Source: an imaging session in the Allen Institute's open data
# A somatostatin neuron's response rises and falls with a drifting eye

One inhibitory neuron in this mouse's primary visual cortex had a favourite photograph. On some appearances of that picture its fluorescence rose by more than 600%, and on others by less than 30%. The mouse gave up its task partway through the hour, and its pupil swelled and shrank throughout, so motivation or arousal would be the natural explanation. The best predictor was instead where the eye happened to be pointing. A slow sideways drift of the eye, probably of several degrees, went with a fourfold change in the cell's response.

The neuron was one of just three somatostatin cells recorded in this session. Three cells cannot describe a population, but each was followed through thousands of stimuli. Two of them were selective, strongly visual cells that lit up more for a repeated picture than for its first flash. The third gave only a dozen bursts, most of them while the screen was blank.

## The circuit and the experiment

Somatostatin (Sst) interneurons are known from other work as a feedback brake on the cortex. In the upper layers they collect excitation from nearby pyramidal cells and return inhibition to pyramidal dendrites. Their excitatory synapses facilitate, starting weak and strengthening with repeated use. They also trade inhibition with VIP interneurons, which are active during arousal and locomotion. Sst cells in visual cortex prefer high contrast and are only weakly selective for the orientation of gratings (Millman et al., 2020, eLife). They are often pictured as reporting the overall level of local activity.

The three cells, here called A, B and C, lay 165 µm deep, in layer 2/3 of a seven-month-old male mouse. They carried the calcium indicator GCaMP6f and were imaged about 11 times a second. Responses are given as the percentage rise in fluorescence above rest, an indirect measure that can exaggerate differences in firing.

The head-fixed mouse watched a photograph flash for a quarter of a second every three quarters of a second. After a series of typically 12 flashes the picture changed, and a lick at that moment earned water. The eight pictures were very familiar, from 72 earlier sessions. This was the first session in which occasional flashes were left out. Five minutes of grey screen came before and after the hour-long task, and a 30-second film was shown ten times at the end.

The mouse worked for 17 minutes, catching 60 of 84 changes. Then it quit, and caught one of the remaining 251. It stood still about nine-tenths of the time.

Some screen light leaked into the microscope. The leak confirmed that stimulus and imaging clocks agreed to within 30 ms, and it was removed along with the background glow around each cell.

## Two cells share the same three pictures

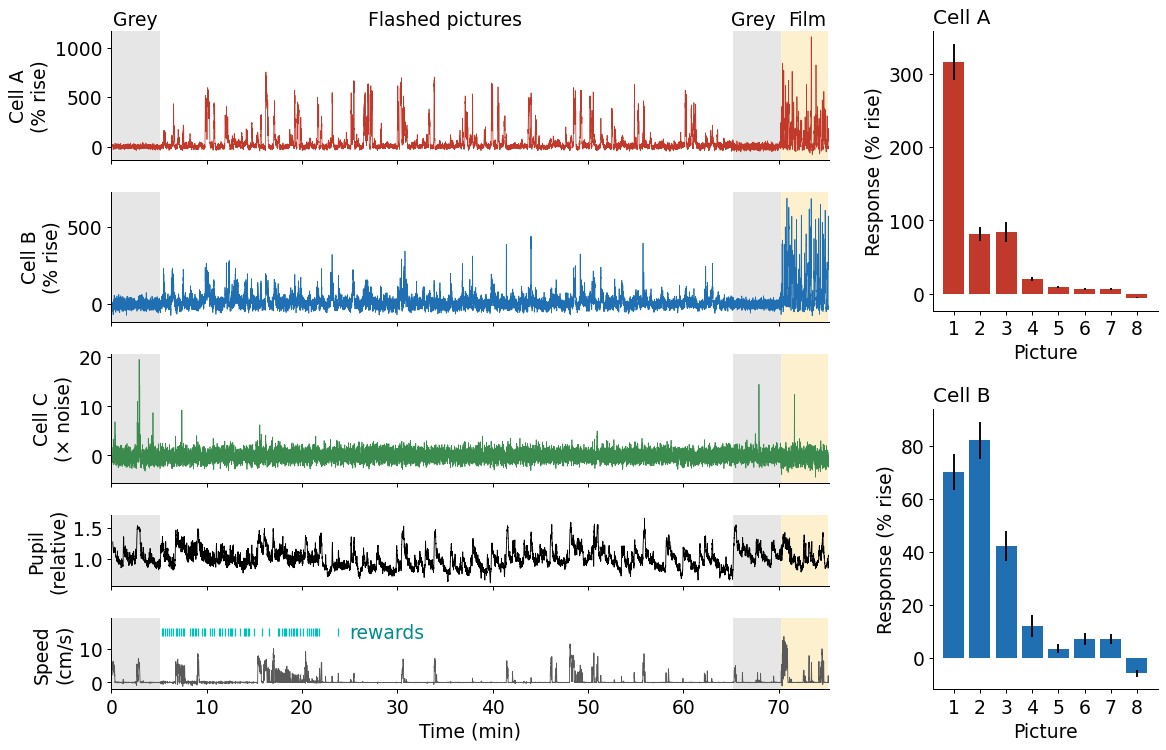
The traces show the whole session, and the bars show the mean response to each picture, numbered roughly by effectiveness. Cell A rose by 317% for picture 1, by a little over 80% for pictures 2 and 3, and by 20% or less for the other five. Cell B rose by 70%, 82% and 42% for the same three pictures and by 12% or less for the rest. The same three pictures led in both half hours. Responses began about 110 ms after the picture appeared and peaked near 300 ms, just after it had gone.

So the inhibition from these cells was far from a uniform blanket. Five of eight thoroughly learned scenes hardly recruited them at all. The probable reason is that both draw on pyramidal cells that view the same part of the screen, and only three pictures put enough of the right structure there. The pictures themselves were not available to check this. Only cell A singled out picture 1, which suggests that the two cells weight their inputs differently.

## A small shift of the eye goes with a fourfold change in response

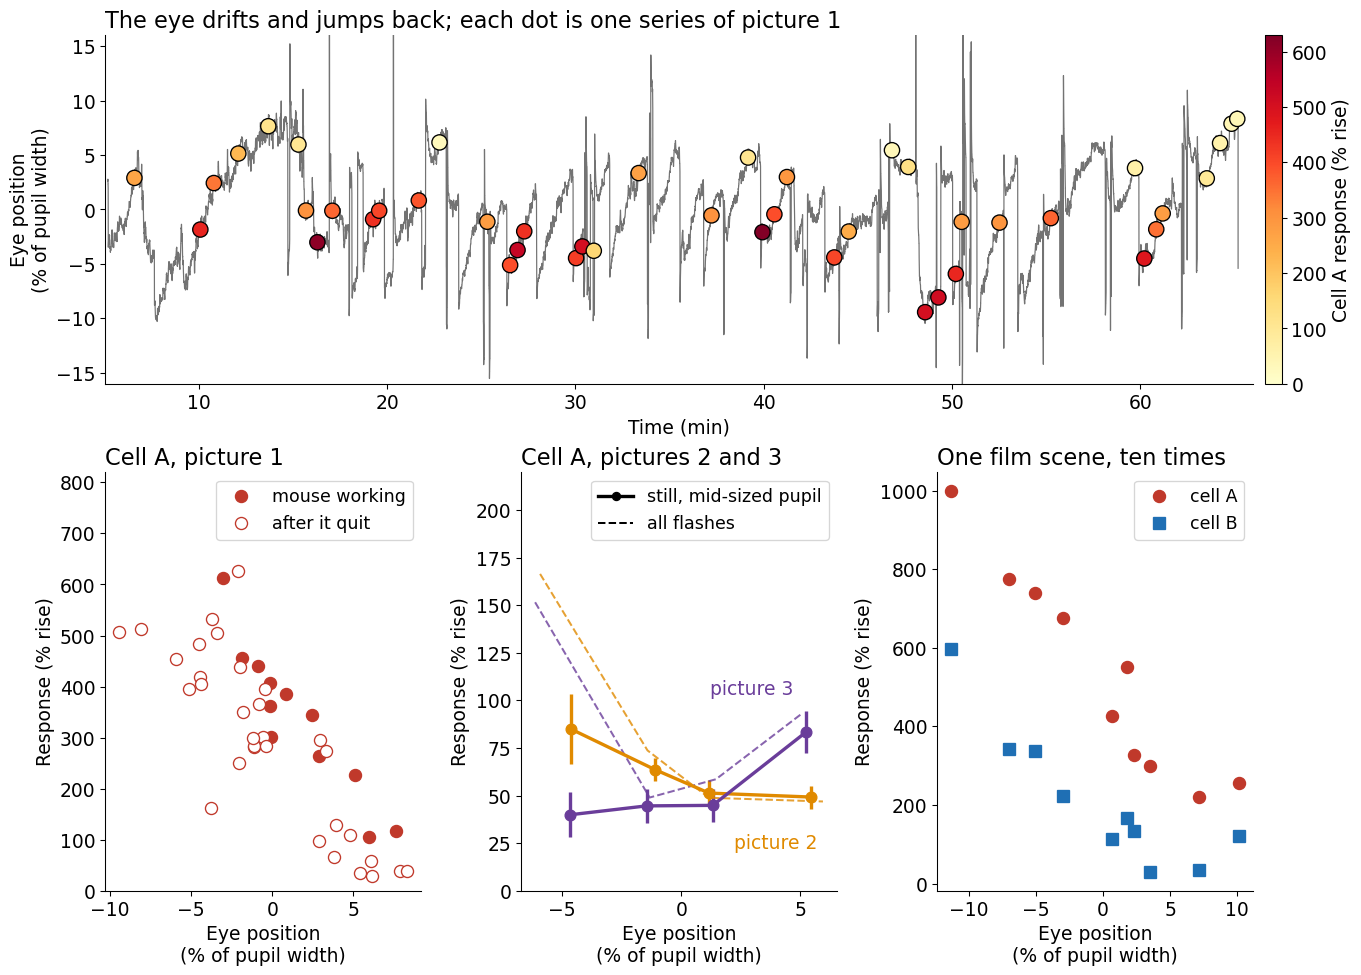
The eye of this resting mouse was never quite still. It crept sideways and then jumped back in a saccade, tracing the sawtooth in the top panel. In 28 of 34 long pauses between saccades it crept the same way, typically by 4% of the pupil's width per minute. Of 51 saccades that ended a pause of ten seconds or more, 45 went the opposite way.

Cell A followed this sawtooth. Across the 44 series of picture 1, its response correlated with horizontal eye position at −0.82. Sliding the eye record out of register with the cell never gave a correlation stronger than 0.60. In the quarter of flashes with the eye furthest to one side, the response averaged 486%. In the quarter furthest to the other side, it averaged 126%. These positions differ by about a tenth of the pupil's width. The camera was not calibrated in degrees, but for a typical mouse eye that would be roughly five.

Arousal is the serious rival, because the pupil tended to narrow as the eye drifted. Several observations weigh against it. Eye position predicted about 40% of the variance in single-flash responses in held-out parts of the session. Pupil size predicted 14%, and added nothing once eye position was known. With the mouse still, the pupil near its median size and no recent saccade, the response still fell from 516% to 159%. The relationship held while the mouse worked and after it quit (lower left). Brain movement and time in the session did not account for it.

The direction of the effect also seemed to depend on the picture. Under those same quiet conditions, the drift that weakened picture 1 lowered cell A's response to picture 2, from 85% to 49%. It doubled the response to picture 3, from 40% to 83% (lower middle, solid lines). A general loss of excitability could not do that. This reversal is much less secure than the main effect, resting on six or seven series at each extreme. With all flashes included (dashed lines), picture 3 was strongest on the same side as the other two, because of a few very large responses just after saccades.

The simplest mechanism lies in the geometry of vision. The eye carries the cell's receptive field across the picture, bringing an effective feature in or out of it. No signal about eye position need reach the cortex. If so, whatever pooling this Sst cell performs leaves it sensitive to a shift of several degrees. Cell B showed the effect for picture 1, falling from 108% to 36%. In the quiet conditions its response to picture 2 tended the other way, rising from 53% to 108% while cell A's fell.

## The film reveals cell B's range and repeats the eye effect

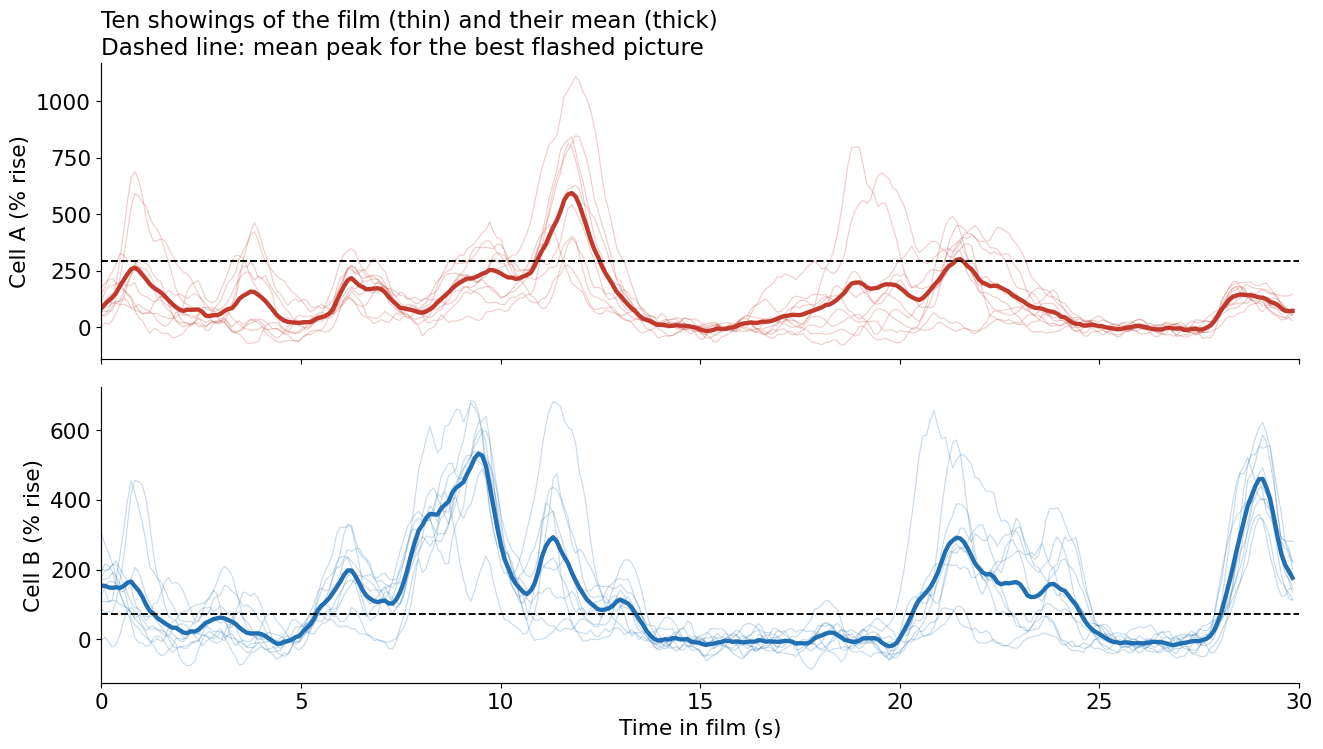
Cell B looked like a weak cell during the task. In the film, its mean response peaked at 532%, seven times the peak for its best picture measured in the same way. Cell A peaked at 594%, twice its average peak for picture 1, although that picture came close when the eye was well placed. Each cell had its own best moment, a little over two seconds apart, and both fell quiet together in two stretches of the clip. Single showings resembled each other, with correlations of 0.55 for A and 0.74 for B, against at most 0.17 when their timing was scrambled.

The familiar pictures therefore usually used only a small part of cell B's range. Motion and unbroken stimulation probably suit a cell with facilitating inputs better than brief flashes do. However, the film also differed in content, familiarity and apparently brightness, and the mouse walked more during it.

The film gave a separate test of the eye effect, because the eye now jumped about 13 times a minute instead of twice. In cell A's best scene, the response ranged from about 200% to 1,000% over the ten showings and correlated with eye position at −0.96. Cell B's response to that scene did the same, at −0.89 (lower right of the eye figure), although its own best scene showed no such effect. Over the whole clip, eye position accounted for 56% of the variation between showings in A and 34% in B, where chance gives 11%. Pupil size accounted for 20% and 17%. The sign of the eye effect was reversed in the opening seconds of the film, as expected if the eye was moving different features into view.

## Repetition builds the calcium signal, and a gap sets it back

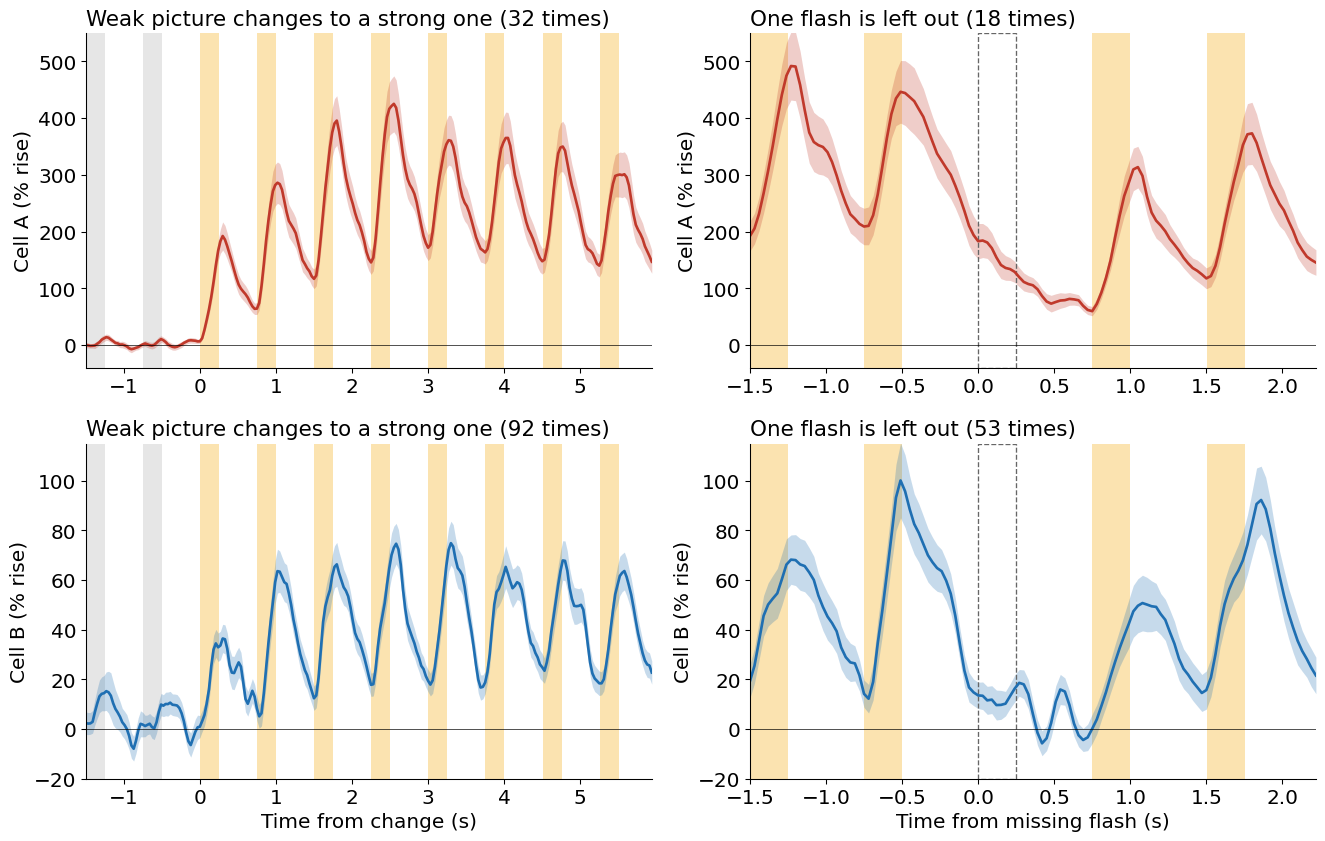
The task rewards noticing the first flash of a new picture. For these cells, that flash was the weakest of the series. The left panels show a change from an ineffective picture to an effective one, meaning picture 1 for cell A and pictures 1 to 3 for cell B.

After allowing for the fading glow of the previous flash, cell A gave 139% to the first flash and an average of 256% to the next three. It grew in 29 of 32 series. Cell B went from 30% to 54% and grew in 62 of 92. Both gains are 1.8-fold. Cell B reached its plateau by the second flash. Cell A climbed until the fourth and then sagged, but at flashes seven to ten it was still 1.5 times its starting level. The build-up was just as large after the mouse had stopped licking, so it did not depend on reward.

The build-up partly carried over between pictures. When the preceding picture had also been one of the effective three, the first flash already gave 239% in A and 68% in B, and further growth was only 1.3-fold. This looks more like a trace of recent activity than recognition of a particular picture.

A missing flash evoked nothing (right panels). Once the fading glow was allowed for, the empty slot gave 2 ± 7% in A and −1 ± 3% in B, although the mouse had never met such gaps before that day. VIP cells in this task are known to ramp up through the gap (Garrett et al., 2020, eLife). The gap did leave a trace in the Sst cells. In both, the next response was about a quarter smaller than the other repeats in its series, and cell B had recovered one flash later.

Facilitating synapses that relax over a second or so would produce this pattern. So might inhibition from VIP cells that builds during the gap. Either way, dendritic inhibition would be lightest when a scene first appears and heavier once it persists. This need not be typical: with sustained high-contrast stimulation, only 32% of Sst cells grew more responsive and the rest declined (Heintz et al., 2022, Nature Communications).

The indicator is a real rival here, since it responds more steeply when calcium is already raised. Counting only the rise above the preceding trough, the build-up shrinks to 1.45-fold in A and an unreliable 1.3-fold in B. The setback after a gap is then no longer detectable. A signal that grew as the square of the added calcium could produce the whole build-up, and would also mimic the carry-over. The growth is therefore firm in fluorescence but unproven in firing.

## Arousal strengthens cell B, and both cells weaken over the hour

Cell B depended more on the animal's state than on its eye. With the mouse still, its response to effective pictures grew from 41% in the quarter of flashes with the smallest pupil to 92% in the quarter with the largest. The response rose from 63% to 108% during walking, an effect that could not be separated from the accompanying wider pupil. Cell A also responded more during walking, 443% against 324%, but on too few occasions to rule out chance. Neither cell gained more than a few percentage points from walking during the four weakest pictures.

Arousal thus seemed to amplify a visual response that was already there. That is the opposite of what the simplest account predicts, in which aroused VIP cells shut Sst cells down. It agrees with reports that locomotion increases Sst activity during visual stimulation (Pakan et al., 2016, eLife; Dipoppa et al., 2018, Neuron). Stronger drive from pyramidal cells, or acetylcholine, could outweigh the inhibition from VIP cells.

Both cells responded less after the mouse gave up. Cell A's plain averages for picture 1, 352% before and 313% after, hide most of the change, because the eye happened to be less well placed early on. At the same eye position, its response fell from about 380% to 280%, which is why the filled dots in the eye figure lie above most of the open ones. Cell B declined from 90% in the first 20 minutes to 59% and then 53%.

In neither cell could a step at the moment of quitting be told apart from a gradual decline. Lost motivation and slow adaptation are both candidates. Shifting focus may also contribute, since late in the session cell A's resting brightness fell by about two-fifths while cell B's rose by about a third.

## The pair fluctuates together when driven

When cell A gave an unusually large response to an effective picture, cell B tended to do so too. Their flash-to-flash correlation was 0.50. It remained 0.34 after allowing for eye position, pupil size, walking, time and background glow, and mismatched flashes never exceeded 0.12. Part of their apparent teamwork therefore came from sharing an eye and a state of arousal. The remainder probably reflects common excitatory input, although unmeasured behaviour could contribute.

The correlation fell to 0.16 for the four weakest pictures and to 0.04 on the grey screen, where little but measurement noise was left. In ten minutes of grey, neither cell produced one clear transient, meaning a rise of five times the noise, or about 70–90%. During the task they produced 345 and 166. They stayed quiet on grey through 55 seconds of walking and 14 saccades, so eye movements alone did not visibly excite them. No spontaneous event resembled their evoked responses, although single spikes or steady background firing would have gone unseen.

This quiet departs from the finding that locomotion activates most Sst cells in front of a grey screen (Dipoppa et al., 2018). This mouse only walked slowly, which may have been too little to bring these two cells to threshold.

## A faint third cell bursts rarely, when the others are quiet

Cell C was dim and was not excited by any picture or reliably by the film. It produced only 12 clear transients in 75 minutes, the largest about 20 times the noise. Eight came on the grey screen, which took up 13% of the session. Eight of the 12 also came during walking, which took up 11%. Both counts include the same five events from one 16-second walk on grey, and counting that walk once leaves four of eight in each case. Its only three transients in the task all came while the mouse walked during picture 8, the picture that drove A and B least.

Brain movement is an unlikely source. The other two cells showed no matching jumps, and two of the largest transients came with the mouse at rest. However, the transients flickered from frame to frame twice as much as those of A and B. An optical artefact, such as signal bleeding in from a deeper plane imaged at the same time, is not excluded.

If the bursts are its own, cell C may belong to a different Sst subtype, driven by arousal and held down by visual input. It may even be inhibited by cells like A and B, or be another kind of interneuron caught by the genetic label. These are guesses from a dozen events.

## What this session adds

In this one mouse, two neighbouring Sst cells carried selective visual signals. They were quiet without a suitable pattern, built up calcium as it repeated, and gave no signal for a missing flash. The most distinctive result is how much of the strongest cell's apparent unreliability was orderly. Over minutes it seemed to tire and recover, while an unchanging picture was most likely sliding slowly across the retina and snapping back.

